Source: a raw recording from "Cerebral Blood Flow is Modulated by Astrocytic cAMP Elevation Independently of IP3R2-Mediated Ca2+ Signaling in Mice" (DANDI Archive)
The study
Astrocytes wrap the brain's blood vessels. The authors ask whether a rise in astrocytic cAMP changes vessel diameter, and whether that needs calcium release through IP3R2. In test mice, astrocytes express bPAC, an enzyme that makes cAMP under blue light.

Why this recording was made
It is one of many, from the control group compared with bPAC mice; what the controls express is not stated. The mouse is a 10-week-old female C57BL/6J under ketamine-xylazine, with somatosensory cortex viewed from above by one-photon macroscope. Albumin-mScarlet labels plasma, so surface vessels are bright. Left: fluorescence. Right: smoothed change from the first 18 s, black -5% to white +5%, mid-grey none. Bright lines along both walls mean widening, dark lines narrowing; one bright and one dark wall means movement. Slow, even brightening of all vessels can come from background bleaching. A 25 ms blue-light pulse is expected at about 19 s, but is not stored or clearly visible. The clip covers 0 to 119.2 s; each of 150 frames averages 4 raw frames (0.8 s). Sideways shifts were corrected and broad brightness changes divided out. Scale is not recorded; the view may be rotated or mirrored.

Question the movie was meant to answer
Does the diameter of surface vessels change after a blue-light pulse in a control mouse, and if so, when and where?

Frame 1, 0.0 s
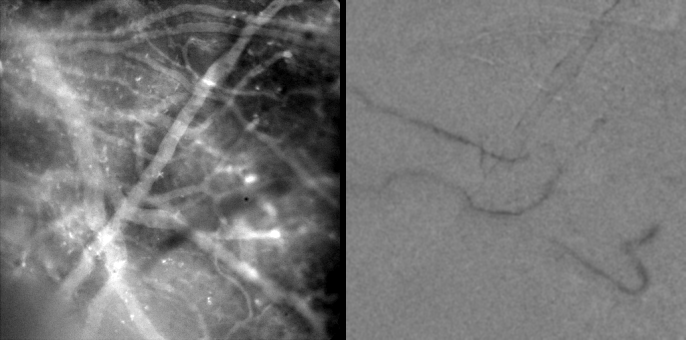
The cortical surface is resting before any light pulse, yet some of its vessels already give less plasma signal than their average. Albumin-mScarlet stays in the plasma, so it marks the lumen of the pial network: broad trunks, probably mostly veins, and thinner branches crossing among them. In pial arterioles, rings of smooth muscle set diameter. Calcium entry and myosin phosphorylation tighten them, while potassium efflux, nitric oxide and other dilator signals relax them. Astrocyte endfeet wrap the vessels that dive into the tissue, and the study asks whether raising astrocytic cAMP changes calibre. This mouse belongs to the control group, so its response to blue light tests what light, anaesthesia and spontaneous activity do without that cAMP drive.

At this moment a few long, winding vessels, including one that curves in a hook and one that turns back in a side loop, lie below their 18 s mean, while most of the field is unchanged. The loss is a single dark line along each vessel, not a dark line on each wall, so it does not by itself show narrowing. Unlabelled red cells packed more densely would dim the plasma label in the same way. Whole-field bleaching would not pick these vessels out. The large straight trunk shows only faint dark edges. One frame cannot show whether this state is part of a rhythm.

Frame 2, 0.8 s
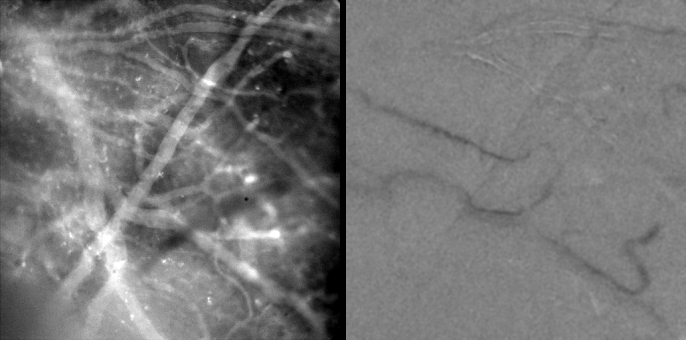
The winding network stays dim for a second frame, about as dark as before or slightly darker along the hook, the side loop and the line on the other side of the trunk. This persistence argues against single-frame noise. It does not exclude heartbeat or breathing: the raw frames are 0.2 s apart, so a beat close to five per second would be caught at nearly the same phase each time and could look like a slow change. Spontaneous vasomotion is another possibility, since mouse cortical arteries are reported to oscillate at 0.05 to 0.25 Hz (PMC12361817). A rhythm is still not shown.

The large trunk's faint dark edges have mostly faded. A thinner pial vessel does appear to change calibre: the lower of two arching vessels, its branch toward the trunk and its continuation beyond now carry thin bright lines, partly along both walls, and measure nearly 3% wider than their 18 s average. Paired lines suggest slight widening of a pial arteriole, although one frame is weak evidence and small movement could add to it.

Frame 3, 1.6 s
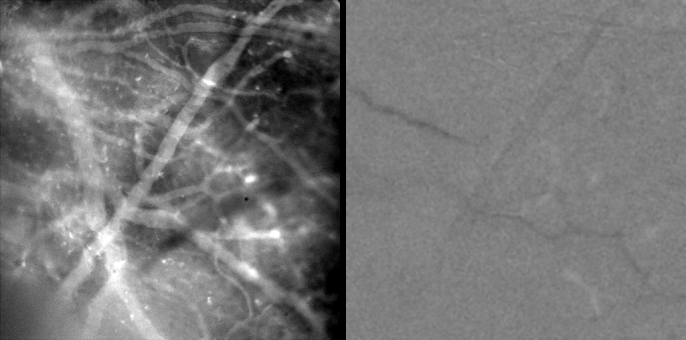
The winding network is refilling with plasma signal segment by segment. The hook and side loop have returned to about their 18 s mean within 0.8 s, while the line on the other side of the trunk is still partly dark. A fainter dark course now runs from the same junction as the hook out toward the tissue beyond, so dimming is fading from one set of branches while it lingers in another. That pattern fits a change in what the vessels contain: the packing of unlabelled red cells can change from branch to branch. The hook barely stands out from its surroundings in the albumin-mScarlet image, so a change in its width alone would alter brightness little.

Such a fast return does not fit a single slow vasomotion cycle lasting ten seconds, but a quicker rhythm, or arterial pulsation sampled at intervals, remains possible. The trunk again has faint dark edges, and the arching arteriole has lost most of its bright lines as its width falls back toward average. No sustained diameter change is established.

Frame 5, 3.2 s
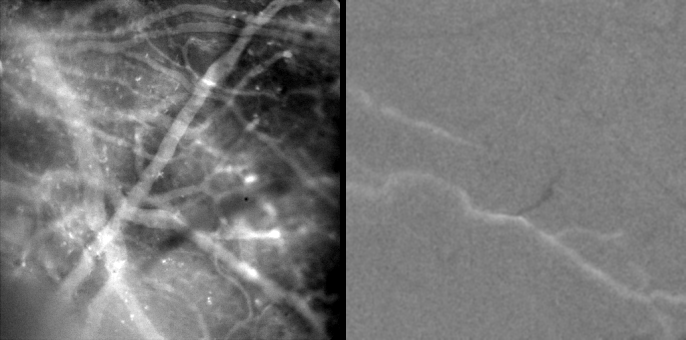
A thin, branching network that crosses the large trunk fills with plasma signal in sequence, while the trunk itself shows no calibre change. At 2.4 s the hook, the side loop and the line on the other side of the trunk brighten strongly, the loop by about 3%. By 3.2 s the hook has fallen below its mean and a broader course from the same junction is bright along its length. Hook, loop and broad course keep the same positions whether dark or bright, so they are real lumens.

The likely immediate cause is changing packing of unlabelled red cells: plasma-rich stretches shine with albumin-mScarlet, red-cell-rich ones dim. Red cells are known to divide unevenly at branch points (PMC5114676). The network's course across the trunk suggests a separate layer, perhaps dura, though this is a guess, and the thin-then-broad order would suit an artery and its companion vein. The arching pial arteriole is slightly narrower along its far continuation now than at 0.8 s, which hints at a pressure change shared by both systems. All this precedes the expected pulse, so light cannot be its cause.

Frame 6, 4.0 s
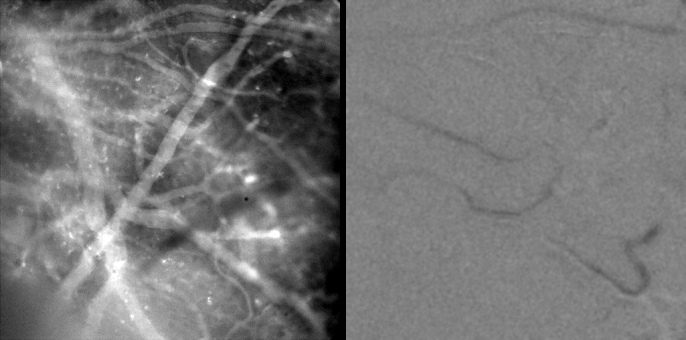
The crossing network has swung from plasma-rich back to red-cell-rich within 0.8 s, again while the large trunk keeps its calibre. The stretch leading into the junction and the line on the other side of the trunk were both above their mean and are now below it, along the same courses. The hook and side loop are dark again, as they were at 0.0 and 0.8 s, so the network has completed one full dark-bright-dark cycle in about 4 s. The last brightness lingers at the far end of the broad course, which emptied later than the hook and loop. Flow direction cannot be read from frames this far apart.

The lower arching arteriole has widened slightly again, by about 2% from its 18 s average, as the network dims. Both also held this relation at 0.8 s. Two cycles would be needed to trust it, but a pressure wave reaching the pial and crossing vessels together would explain both. The upper arching vessel also dims, as a single line across its lumen, so changed contents explain it better than constriction.

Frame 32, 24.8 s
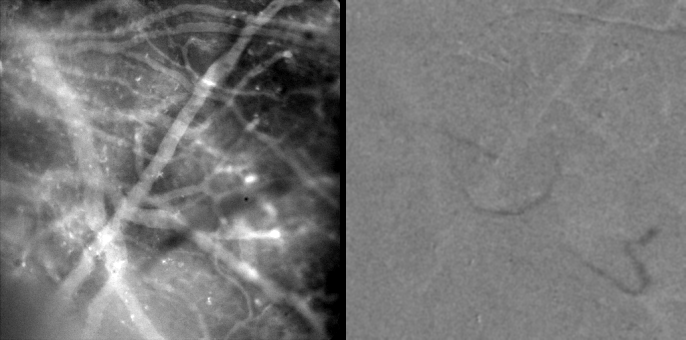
The crossing network keeps cycling as it did before the expected pulse, and the pial vessels show no lasting calibre change about 5 s after it. The network has flared near 6.4, 10.4, 14.4 and 22.4 s, so its rhythm of roughly 4 s predates the light. In the latest cycle brightening begins in the side loop at 21.6 s, fills the thin winding branches, then shifts to the broader course as they dim. The same order has recurred in each clear flare. Plasma-rich blood may pass through thin feeding vessels and then a companion vessel, as in a meningeal artery and its vein, though this is a guess.

The lower arching vessel shows true wall movement in the same rhythm. Both its walls darken together, with a narrowing of 2 to 3%, near 6.4 and 10 s when the network flares, and it is about 1.5% wider than average now, with the network dark. That marks it as a pial arteriole and points to pulsation or a shared pressure wave. The upper arch dims and brightens across its lumen, including a brief brightening at 20.0 s, but it did the same at 7.2 s. The trunk widened by about 2% along both walls from 16.8 s, before the pulse, and was back near average by 20 s.

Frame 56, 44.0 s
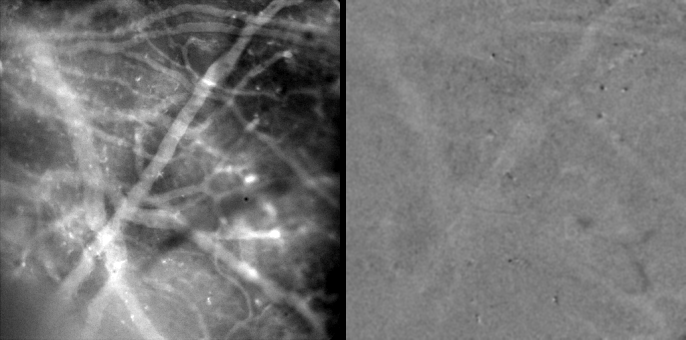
The strongest network event since the expected pulse came about 8 s after it, and it repeats what the vessels did before. At 26.4 to 27.2 s the hook, loop and crossing line flare together, and the lower arching arteriole narrows by 3 to 4% along both walls, then recovers by 28.8 s. The same pairing was seen near 6 and 10 s, so light need not be invoked. From then until 44.0 s the network still cycles at roughly 4 s, with weaker swings.

Because the network and the arteriole walls share this rhythm while the trunk does not, arterial pulsation is my leading guess. Raw frames 0.2 s apart could strobe a beat near 4.7 per second, about 284 per minute, into a 4 s rhythm. Heart rates of 200 to 300 per minute are used under ketamine-xylazine (PMC8222234). A real slow pressure wave or vasomotion is not excluded.

The upper arch brightened from 26.4 to 28.8 s and then faded. Both broad trunks sit slightly above their early mean, mostly across the lumen, which fits background bleaching better than smooth-muscle relaxation. A patch beside the bright tissue spots has begun to dim since about 34 s. Paired bright and dark specks suggest very small tissue displacement.

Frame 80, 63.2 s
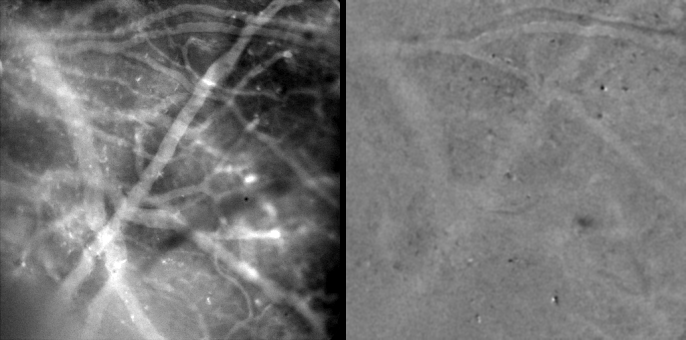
The arterial rhythm continues about 44 s after the expected pulse, and one pial arteriole may also be widening slowly beneath it. At 63.2 s the lower arching vessel is about 3% wider than its early average and its continuation beyond the trunk about 4% wider, with both walls raised. Part of that is cycle phase, since they were near 1 and 2.5% at 60.8 s. Taken over whole cycles, the continuation has drifted to about 2.5% above its early width and the arch to about 1%. This began gradually with no step at the pulse, so weak spontaneous relaxation or imperfect background correction is more likely than a light response. The dark line beside it belongs to the upper arch, a different vessel, and is not evidence that the arteriole moved sideways.

The upper arch made the largest slow swing: it brightened across its lumen by about 1% between 45 and 53 s, then fell below its mean by 59 s. The network flared strongly at 52.8 s and more weakly in other cycles. Both trunks gain steadily across the lumen without a matching width change, as background bleaching would produce. The soft dark patch beside the bright tissue spots has deepened to nearly 2% below its early mean. Nearby tissue has not shifted, so a local loss of signal is more likely than displacement.

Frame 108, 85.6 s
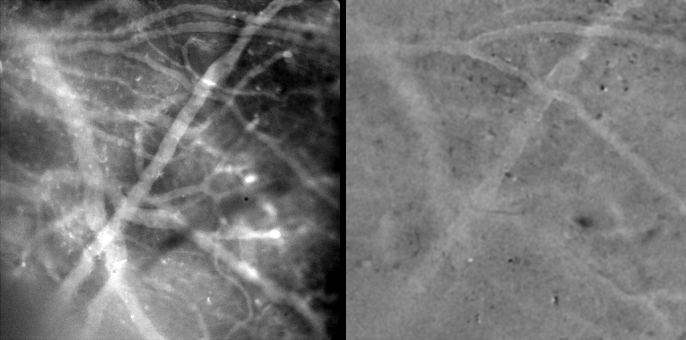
By about 66 s after the expected pulse, the arching arteriole is still pulsing in the 4 s rhythm and its continuation beyond the trunk stays slightly wide. Both are near the wide phase at 85.6 s, by about 3.5 and 5.5%. The arch was narrower than average 1.6 s earlier, when the network flared, so most of the apparent gain now is the phase of the cycle. Averaged over cycles, the arch is about 1% and the continuation about 3.5% above the early width. Slight spontaneous relaxation remains plausible, and the slow drift gives little sign of a light-triggered response.

The crossing network flares strongly at 80.0 and 84.0 s, and each time its thin hook and side loop lead the broader companion course, which stays bright at 84.8 s. My weaker swings at 44 and 63 s were therefore not a lasting decline. Arterial pulsation sampled at changing phases could explain this variation. The upper arch brightened across its lumen from about 74 to 78 s and has since faded, a slower swing of its own. The large trunk has brightened at every phase and faint bright edges allow a widening of about 1%, but the gain mostly fills the lumen and still favours background bleaching.

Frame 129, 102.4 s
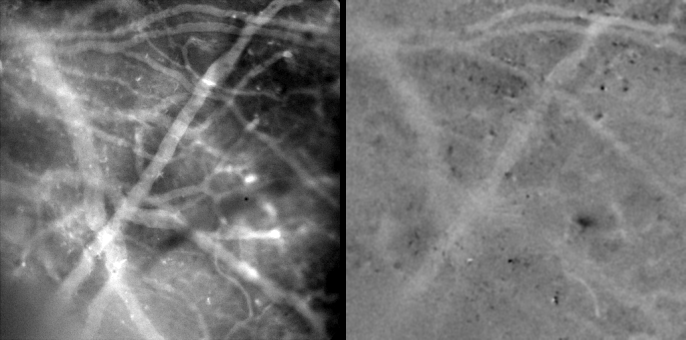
About 83 s after the expected pulse, the main new event is a brief widening of the large trunk. Between about 97.6 and 101 s both of its walls brighten, and along the middle the edges match or exceed the lumen. Its fitted width rises about 3% there and somewhat more toward its upper end, then falls back by 102.4 s. A probable vein has little active tone on this time scale, so passive distension from a short rise in venous pressure is the likely reason, perhaps a deep breath, though nothing here records one. A similar smaller widening began before the pulse, near 17 s, so light is not needed to explain it. The other broad trunk does not show the same transient clearly.

The arching arteriole keeps its 4 s pulsation, narrowing near 100 s and recovering by 102.4 s. Its continuation beyond the trunk stays 3 to 4% above its early width over whole cycles, so the slow drift has levelled off and not reversed. The upper arch swings across its lumen, bright near 88 to 91 s and again at 102.4 s.

The broad vessel leaving the trunk junction is bright at 98.4 s, weaker at 99.2 s, bright again at 100.0 s and mostly faded by 101.6 s. Such quick reversals argue against lasting smooth-muscle relaxation and fit the pulsatile rhythm of the crossing network.

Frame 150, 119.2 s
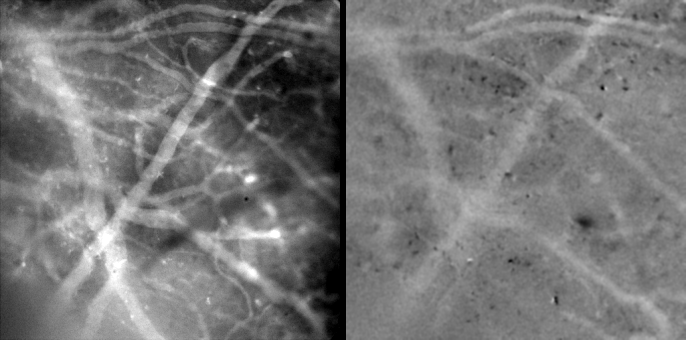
By about 100 s after the expected pulse, the control vessels have still shown no clear light-linked dilation. Both broad trunks stay slightly above their early mean throughout the final cycle, mostly across the lumen, which fits background bleaching better than paired-wall widening. The large trunk's brief widening near 99 s has not returned. The arching arteriole still pulses: it narrows at 117.6 s and ends about 3% wider than early average, with its continuation beyond the trunk about 5% wider. Averaged over the last cycles the arch is close to its starting width and the continuation about 3% above it, so weak spontaneous relaxation of that segment is still possible.

The crossing network is still active: its hook and side loop light up from 116.0 s and flare at 116.8 s, the path across the trunk junction peaks at 117.6 s, and most of it fades by 118.4 s. The broad companion course was already raised at 115.2 s because of its slow gain, but its peak again follows the thin vessels by roughly 0.6 s, as in nearly every earlier flare. An artery filling before its vein would give that order, although sampling a faster beat could also produce a fixed lag. This rhythm began before the pulse, so light is not needed to explain it.

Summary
Albumin-mScarlet fills the plasma of pial vessels, whose smooth muscle sets arteriolar diameter. Two systems appear to share this view. Broad trunks, probably veins, and a lower arching arteriole that continues beyond the trunk form the pial bed. A thin branching network crosses the trunk, perhaps in the dura.

That network was active from the first frame, dark at 0.0 s and bright at 2.4 s, and it returned at about 4 s intervals with varying strength, still flaring at 116.8 s. Its thin hook and loop led the broader companion course by about 0.4 s in nearly every clear flare. The arching arteriole shared the rhythm in opposite phase: both walls drew in by up to about 3% when the network flared, before the pulse as well as after. The trunk did not share it. Arterial pulsation, slowed by sampling, is my best guess; a real slow pressure wave or vasomotion is the alternative. Changing red-cell packing probably makes the network's brightness follow the pulse. The upper arch swung more slowly, in lumen brightness only.

Slower changes were small. Both trunks gained signal across the lumen throughout, as background bleaching would produce, and other recordings from the dataset show the same. The arteriole's continuation drifted to 3 to 4% above its early width and stayed there. The large trunk widened briefly, by about 3%, near 99 s.

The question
The movie answers this partly. I saw no diameter change that starts with the expected pulse at about 19 s. From 19 to 25 s the trunk's average width stayed within about 0.6% of its early value; its small widening had begun at 16.8 s, before the pulse. The arteriole kept pulsing as before: its narrowing at 27.2 s resembled those near 6 and 10 s. The slow drift of its continuation built up gradually over about a minute with no step, and weak relaxation, a slow effect of light or imperfect background correction could each explain it. Without a pulse record or scale, small slow changes cannot be assigned a cause, and one control cannot speak for its group or test cAMP or IP3R2.

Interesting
1. The crossing network and the pial arteriole move together, in opposite phase. Fast networks with a rhythm near 4 s also appear in recordings of two other control mice, so this is not peculiar to this animal. I am confident that the arteriole's walls move, but less sure of the network's layer or whether the 4 s period is real. Imaging faster than 50 frames per second with an electrocardiogram would test for aliasing, and two-photon depth scans would place the layer.

2. A soft patch beside bright tissue spots starts darkening near 34 s and reaches about 3% below its early mean, while the neighbouring network vessel keeps flickering. The surrounding tissue does not shift with it, so sideways displacement is unlikely. Bleaching of local label, less plasma in a deeper vessel or a local focus change could explain it. Two-photon imaging with a second plasma dye and a fixed tissue marker could separate these.

3. The large trunk widens along both walls for a few seconds near 99 s, and less strongly near 17 to 19 s, then recovers. A passing rise in venous pressure, such as a deep breath, could do this, though I hold it weakly. Recording respiration and line-scan diameters of trunk and arteriole together would test it.

